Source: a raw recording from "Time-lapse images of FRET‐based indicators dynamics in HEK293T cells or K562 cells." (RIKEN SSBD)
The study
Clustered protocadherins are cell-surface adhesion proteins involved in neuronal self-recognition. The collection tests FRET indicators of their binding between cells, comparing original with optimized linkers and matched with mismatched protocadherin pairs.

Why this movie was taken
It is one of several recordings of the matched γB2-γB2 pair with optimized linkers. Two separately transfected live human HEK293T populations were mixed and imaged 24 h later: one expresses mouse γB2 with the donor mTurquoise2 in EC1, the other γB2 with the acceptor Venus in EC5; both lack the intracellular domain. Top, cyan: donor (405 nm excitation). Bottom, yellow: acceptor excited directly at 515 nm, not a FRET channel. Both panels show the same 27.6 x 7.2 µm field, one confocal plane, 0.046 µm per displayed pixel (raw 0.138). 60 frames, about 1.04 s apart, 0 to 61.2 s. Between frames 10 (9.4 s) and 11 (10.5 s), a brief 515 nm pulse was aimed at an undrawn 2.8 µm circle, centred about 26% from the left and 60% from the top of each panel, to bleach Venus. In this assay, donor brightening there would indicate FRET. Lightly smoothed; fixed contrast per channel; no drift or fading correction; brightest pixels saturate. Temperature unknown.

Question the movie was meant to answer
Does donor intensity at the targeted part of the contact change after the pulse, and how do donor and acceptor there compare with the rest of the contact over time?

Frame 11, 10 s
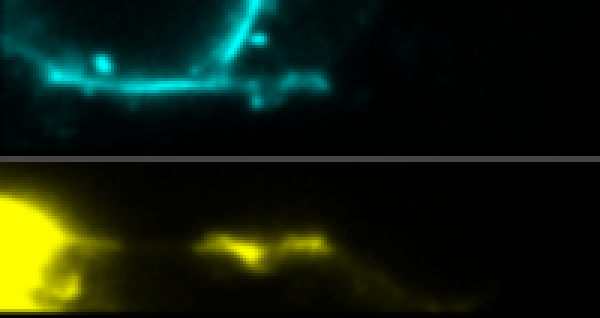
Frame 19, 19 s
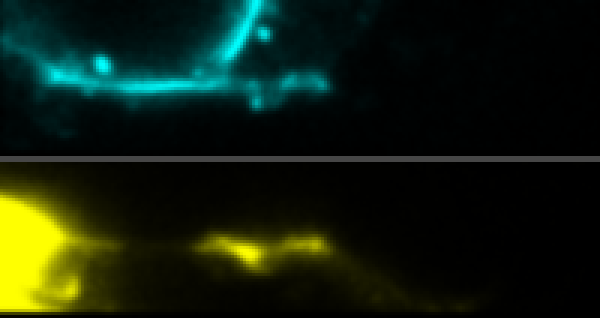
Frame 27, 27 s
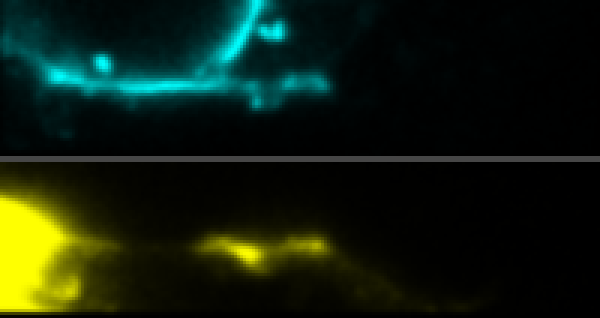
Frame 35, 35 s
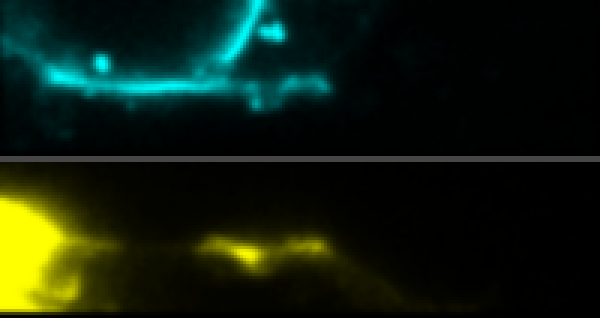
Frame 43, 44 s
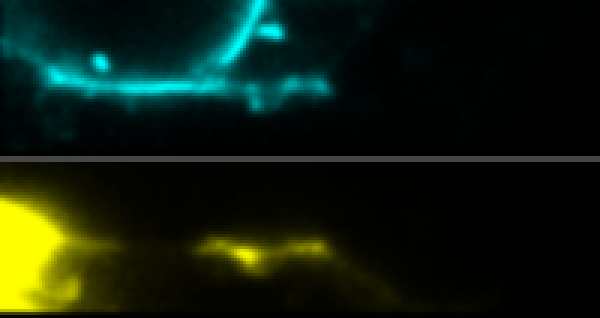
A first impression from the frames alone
Venus-γB2 is nearly immobile on the bleached side of the adhesion while opposing mTurquoise2 stays dequenched. The Venus gap keeps its width and edges for about 51 s, with neither edge filling and no even recovery along its length, while mTurquoise2 opposite holds its abrupt gain of about half. The background predicts the donor step but not this immobility. Removing the intracellular domain makes strong cytoskeletal anchoring through that domain less likely, so trans binding plus side-by-side lattice packing is a reasonable inference. A small fluorescent pool in free membrane, fading under imaging light, or a restrictive cell-cell cleft could also leave the gap unfilled. The donor plateau does not measure donor mobility, because any arriving donor would also meet bleached acceptors.

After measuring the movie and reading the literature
Bleached adhesion protein barely refills within a minute
In 3 of 6 cell-cell contacts, a bleached patch of protocadherin did not measurably refill from the sides over about 50 seconds, and in the other 3 it refilled by only 1 to 7%; what holds the protein in place was not tested.

What is missing comes first: no file offered bleaches free membrane, a non-binding pair or a cis mutant, so the cause of immobility is untested.

What is seen is solid in the main movie. Venus-γB2 in the bleached stretch drops to 10.6% and, corrected for fading, is still 10.6% at the end. Recovery is -0.4%, and stays between -0.6 and -1.1% whichever unbleached flank serves as reference. The edges do not progressively broaden. The same measurement returns injected movement of 0.001 µm²/s and injected mobile pools of 5%, so the bulk moves more slowly than that and a free pool is below about 5%. The donor jumps 1.58-fold and stays near 1.65.

The generalisation is narrower than a glance suggests. A gap persists in 6 of 6 contacts, but refilling is undetectable in only 3 of 6, all with optimized linkers. The fourth optimized contact, 190214_09, refills by about 7%, its edge widens and its donor gain falls from 1.45 to 1.28. Both original-linker contacts refill slightly (1.3 and 4%). Assuming ordinary membrane diffusion, these three have mobile fractions of 0.07 to 0.22. Two original-linker contacts cannot show a linker effect.

The falling donor gain in 190214_09 fits the reader's caution that the donor reports local acceptors, not donor mobility. Donor also brightens slowly in unbleached contact as Venus fades.

Mechanism is inference. The construct lacks the intracellular domain, and donor gain shows trans-proximity in all six contacts. Tail-less γB4 forms an ordered zigzag at HEK293 contacts while full-length γB4 does not (PMC11830823). This makes extracellular assembly the leading explanation, at about 0.6; lattice packing specifically is less certain. Against it, tail-less E-cadherin becomes mobile in junctions despite its cis and trans contacts (PMC4728362), and the size of the donor gain does not follow immobility across contacts. A restrictive cleft, generic slow diffusion and light-induced crosslinking remain open. Since full-length γB4 loses the ordered array, any freezing might belong to the truncated construct.

The source paper, PMC8593154, uses these recordings for FRET efficiency; its Fig. 2d caption says both intensities are plotted over time, so the low Venus trace is probably there, but no mobility analysis was found. Ten searches found no FRAP of a clustered protocadherin at contacts. Immobile adhesion proteins are a known kind of result; what is new is a measured limit for γB2ΔICD, with contact-to-contact variation. Single-plane imaging and light smoothing cannot create the gap, but 50 s cannot exclude slow exchange.

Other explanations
Imaging fade hides refilling: about 0.03. Against: the corrected core is flat with every reference tried, and the same measurement detects refilling in three other movies and in injected 5% pools.

Cleft, crowding or membrane-skeleton restriction without binding: about 0.2. For: no free-membrane control. Against: a non-binding E-cadherin mutant was only 31% immobile in junctions, though in another cell type (PMC4728362).

Light-induced crosslinking or damage by the full-power pulse: about 0.08. For: untested here; PMC4728362 judged it worth a control. Against: with the flanks mobile, fluorescent protein should pile up at or change near a frozen patch; this was not tested, so the argument is weak.

Depleted supply of unbleached protein: about 0.05. Against: bright Venus sits directly beside the gap.

Residual anchoring through the transmembrane or short remaining segment, or endogenous partners: about 0.04. No test.

Donor plateau shows an immobile donor: not supported. A donor arriving in the gap also meets bleached Venus, so the plateau reports dark acceptors. In 190214_09 the donor gain falls as Venus refills, as this reading predicts (1 contact).

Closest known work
Nearest: PMC8593154 (opened), the source of these recordings: same constructs and assay, FRET efficiency only. What is left as new is the mobility reading.
PMC11830823 (opened, passages): γB4 without intracellular domain forms an ordered zigzag at HEK293 contacts, full length does not. Same family, different isoform, electron microscopy; no mobility passage was returned.
PMC4728362 (opened, passages): FRAP at junctions of E-cadherin and its tail, cis and trans mutants; tail-less protein falls to the immobile level of a non-functional mutant (31%). Same kind of measurement, different family, contrasting result.
PMC8901172 and PMC5106212 (opened, passages): cis/trans zipper model, γB2 structures; no FRAP hit.
PMC3847041 and PMC4660814 (opened, keyword search only): N-cadherin mutants; Pcdh trafficking; no FRAP or mobility hit.
Ten searches found no FRAP of a clustered protocadherin at contacts; open literature only.

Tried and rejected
A fixed-line profile gave false loss of signal in drifting contacts; ridge tracking replaced it. The far-donor values in a check (x3.3 in main, erratic in Pre 190222_10) came from near-zero signal and were replaced in a check. Haze below the gap was tried as a free-membrane control (36.8 to 11.9, ending 13.0; haze above fell 18 to 7) but is mostly blur from the contact. Early rises of 1 to 2.5 points after the pulse in Pre 190220_01, Pre 190222_10 and 190222_03 may be a small mobile pool or reversible dark Venus; not separable. Right edges of 190222_03 (0.73 to 0.46 µm) and Pre 190220_01 (0.50 to 0.42 µm) narrow, unexplained, probably drift or shape change. One edge could not be measured in 190214_09 and 190214_02, where the gap reaches the end of the traced line.

Could processing create it? Movies are single confocal planes, not projections or averages. The 0.8-pixel smoothing (0.11 µm) softens edges but cannot hold a gap about 3.7 µm wide open. 8-bit export and fixed contrast limit precision of the 10% floor. Cropping limits the reference in the main movie (13 pixels), and slow refilling beyond 50 s is outside the excerpt. Protein moving in z within a bleached sheet would be invisible.

